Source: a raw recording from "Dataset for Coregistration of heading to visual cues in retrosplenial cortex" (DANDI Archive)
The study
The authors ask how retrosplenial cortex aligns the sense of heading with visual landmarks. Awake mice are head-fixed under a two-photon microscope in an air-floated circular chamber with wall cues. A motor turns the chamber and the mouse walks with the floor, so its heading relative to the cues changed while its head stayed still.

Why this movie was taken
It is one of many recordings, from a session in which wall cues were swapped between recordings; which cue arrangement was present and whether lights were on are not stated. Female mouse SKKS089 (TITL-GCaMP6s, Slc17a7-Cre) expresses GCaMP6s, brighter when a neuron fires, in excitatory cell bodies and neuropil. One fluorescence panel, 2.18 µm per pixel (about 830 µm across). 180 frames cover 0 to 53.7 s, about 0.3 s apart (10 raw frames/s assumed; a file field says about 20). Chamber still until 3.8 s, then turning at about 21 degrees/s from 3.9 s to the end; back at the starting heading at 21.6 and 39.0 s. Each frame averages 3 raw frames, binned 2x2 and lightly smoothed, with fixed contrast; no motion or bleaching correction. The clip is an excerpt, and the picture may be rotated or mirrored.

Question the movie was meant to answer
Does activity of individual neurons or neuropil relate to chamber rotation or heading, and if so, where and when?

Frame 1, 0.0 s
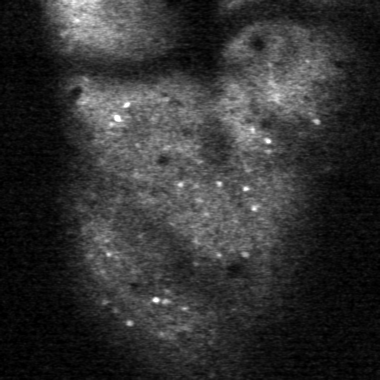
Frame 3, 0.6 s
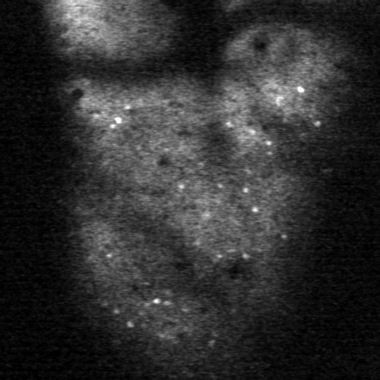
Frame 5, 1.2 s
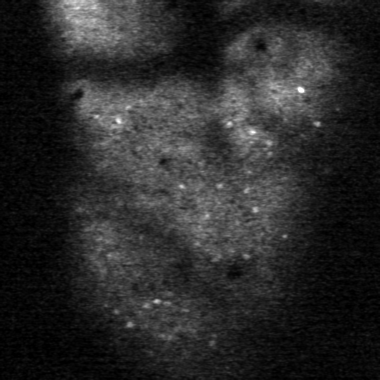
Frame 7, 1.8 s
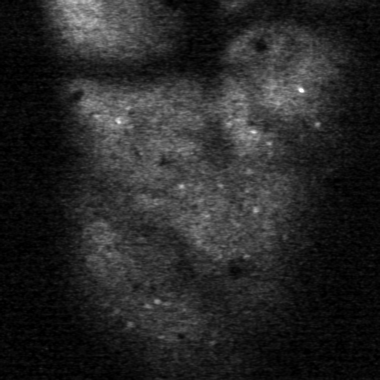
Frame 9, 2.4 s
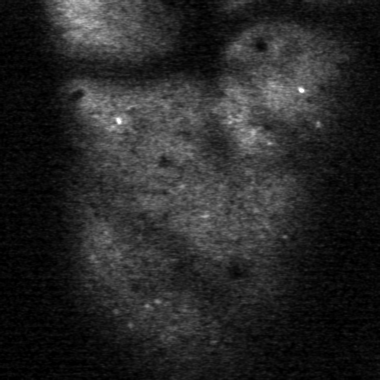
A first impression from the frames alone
The stationary-chamber event at 0 s looks like one of the later turning-related pulses. Seen: at 0 s the brain is sliding back about 4 µm, neuropil is high and decays over 1-2 s, and the outer cells of the mid-field row, the right mid-field cell and cells above the lower gap are lit, much as at 51.9 s. The right mid-field trace at 0 s has the same bright start and drifting fade as later pulses. Inference: the pulse is a body-movement event that rotation makes frequent, and does not need rotation, optic flow or a particular heading. The notes treated the opening decline as earlier activity but did not match it to the later pulse type.

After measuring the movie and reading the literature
Opening brain jolt probably follows previous turn
The brain jolt at the start of this clip moves like the jolts seen while the floor turns, but the floor had probably stopped only about a second earlier and the cell pattern is only loosely alike, so the clip does not show that such events need no rotation.

Whether this event needs rotation cannot be tested from the clip: the recording before the first frame, the chamber speed and a view of the animal are missing. What is seen is the end of one event. The brain slides back about 4 µm and the tissue dims over two seconds.

Mechanically it resembles the jolts during turning. It returns along the same axis as 19 of 19 later lurches. The neuronal likeness is looser. The cells that dim after 0 s correlate 0.51 with the average later pulse, and positively with 17 of 19 individual pulses, with a median of 0.24, no better or worse than later pulses among themselves. But a window starting 2.1-2.7 s, without any lurch, matches equally well (0.46-0.52). Cell overlap is 21 against 17.5 expected, and the fade is slower than all 19 later pulses. Part of the match is therefore a slow decline of cells that are active in turning, not a signature of the jolt.

The stated likeness to 51.9 s fails as a whole-field claim: levels correlate 0.07 and the brightest cells overlap no more than chance, although some named cells recur. Lurches near the same heading do not match either.

The inference that the pulse does not need rotation overlooks the protocol. Rotation runs 90-120 s with 5 s of rest, and the clip holds 3.8 s of it. The excerpt starts fall on a 125 s cycle. My inference is that the chamber stopped about 1.2 s before the first frame, so the jolt came at or soon after the stop and the calcium may date from the turn. None of five other clips shows a jolt in its still window, though one dims by 8%. That speaks against both an obligatory stop response and a common spontaneous jolt, but the windows are short.

The excerpting makes the event look like a pulse starting at its peak. Frame averaging and projection would not produce the shared displacement. A focus change may contribute: most dark landmarks keep contrast, but one gains it as the event fades. Lurch-locked brightening is clear in this clip and one of five others.

Dysgranular retrosplenial cells following running in darkness are known (PMC7438634), so a movement-related pulse outside turning would be expected. The passages read in the source paper do not report these jolts. The decisive check is raw frames 3650-3708 with chamber speed and the behaviour video.

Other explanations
1. Spontaneous stationary lurch that does not need rotation (first reader; about 0.15). For: heading readings -35, -35, -34 from 0 to 4 s mean the return and fade happened with the chamber still; a small neuropil rise near 3.0 s also occurs in the still chamber without a lurch. Against: onset unseen, probable recent stop, 0 lurches in 5 other still windows, and the 3.0 s rise does not share the later pulse vector (rise -0.39, fall 0.12).

2. Response to the stop itself (about 0.1; overlaps the leading account). Against an obligatory response: 5 of 5 other clips start at the same nominal phase without a lurch. Not excluded for this trial.

3. Heading-specific activity at -35° (about 0.03). Level vectors at 22.2 s (-20°) and 38.1 s (-53°) correlate 0.00 with 0 s; no gradient with heading at lags over 10 s.

4. Focus or axial movement as sole cause of the brightness (about 0.07). Against: brightness outlasts displacement; contrast of 3 dark holes correlates 0.09-0.17 with brightness; fall size does not significantly follow shift (Spearman 0.39, p = 0.10). For: hole B contrast rises from 0.58 to 0.73 as the event fades (sd 0.05), so a contribution at frame 1 is possible. One plane and one colour cannot exclude it.

5. Light leak or scaling. Dark corners change far less in raw units than tissue, as scattered light would.

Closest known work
Nearest opened: PMC7438634 (keyword passages). Same: dysgranular retrosplenial excitatory cells in head-fixed mice, calcium imaging, movement-related activity without visual drive (25.9% positively and 17.1% negatively correlated with running in darkness). Differs: run speed measured; no rotating chamber and no brief lurches. Left as new: only the lurch-locked description, which is not established here.

PMC8823706 (keyword passages): retrosplenial angular-velocity, speed and heading coding. Differs: real rotation, electrophysiology.

Abstracts only: PMC10238096, PMC11136495, movement and arousal across dorsal cortex; PMC7318612, axial-motion artefacts; PMC13326863, whisking with whole-body twitches in auditory cortex.

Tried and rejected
- Raw activity levels at 0 s against later lurches: 0.39 and 0.53 at 8.1 and 10.2 s, then -0.23 to 0.09. Later pairs also fall from 0.47 at lags under 3 s to -0.12 beyond 20 s, so this is slow carry-over.
- Lurch specificity: matches to the mean pulse at 2.1-2.7 s came from the ongoing fade. The rise and fall around the 3.0 s peak itself do not match. A clean set of non-lurch pulses was not available (2 peaks, 3.0 and 4.8 s; 4.8 s matches 0.12-0.20).
- Fixed windows after later lurches do not always capture a fall: 4 of 19 give a negative global fall, so the average pulse vector is imprecise.
- Peri-lurch brightening in other movies: above shuffle in 1 of 5 (16005539, same mouse, p = 0.002); 4 of 5 not (p = 0.15-0.75; 16005547 had only 1 lurch).
- Absence of lurches in still windows is weak: about 3.9 s each, and the first seconds of turning are often quiet too.
- Excerpting is central: the clip starts mid-event, so apparent decline from a maximum is partly a cut. Averaging 3 frames blurs a lurch and limits timing to 0.3 s; it would not create the displacement.
- Script errors in checks were fixed and rerun. Searches for brain motion in the skull found no direct match.

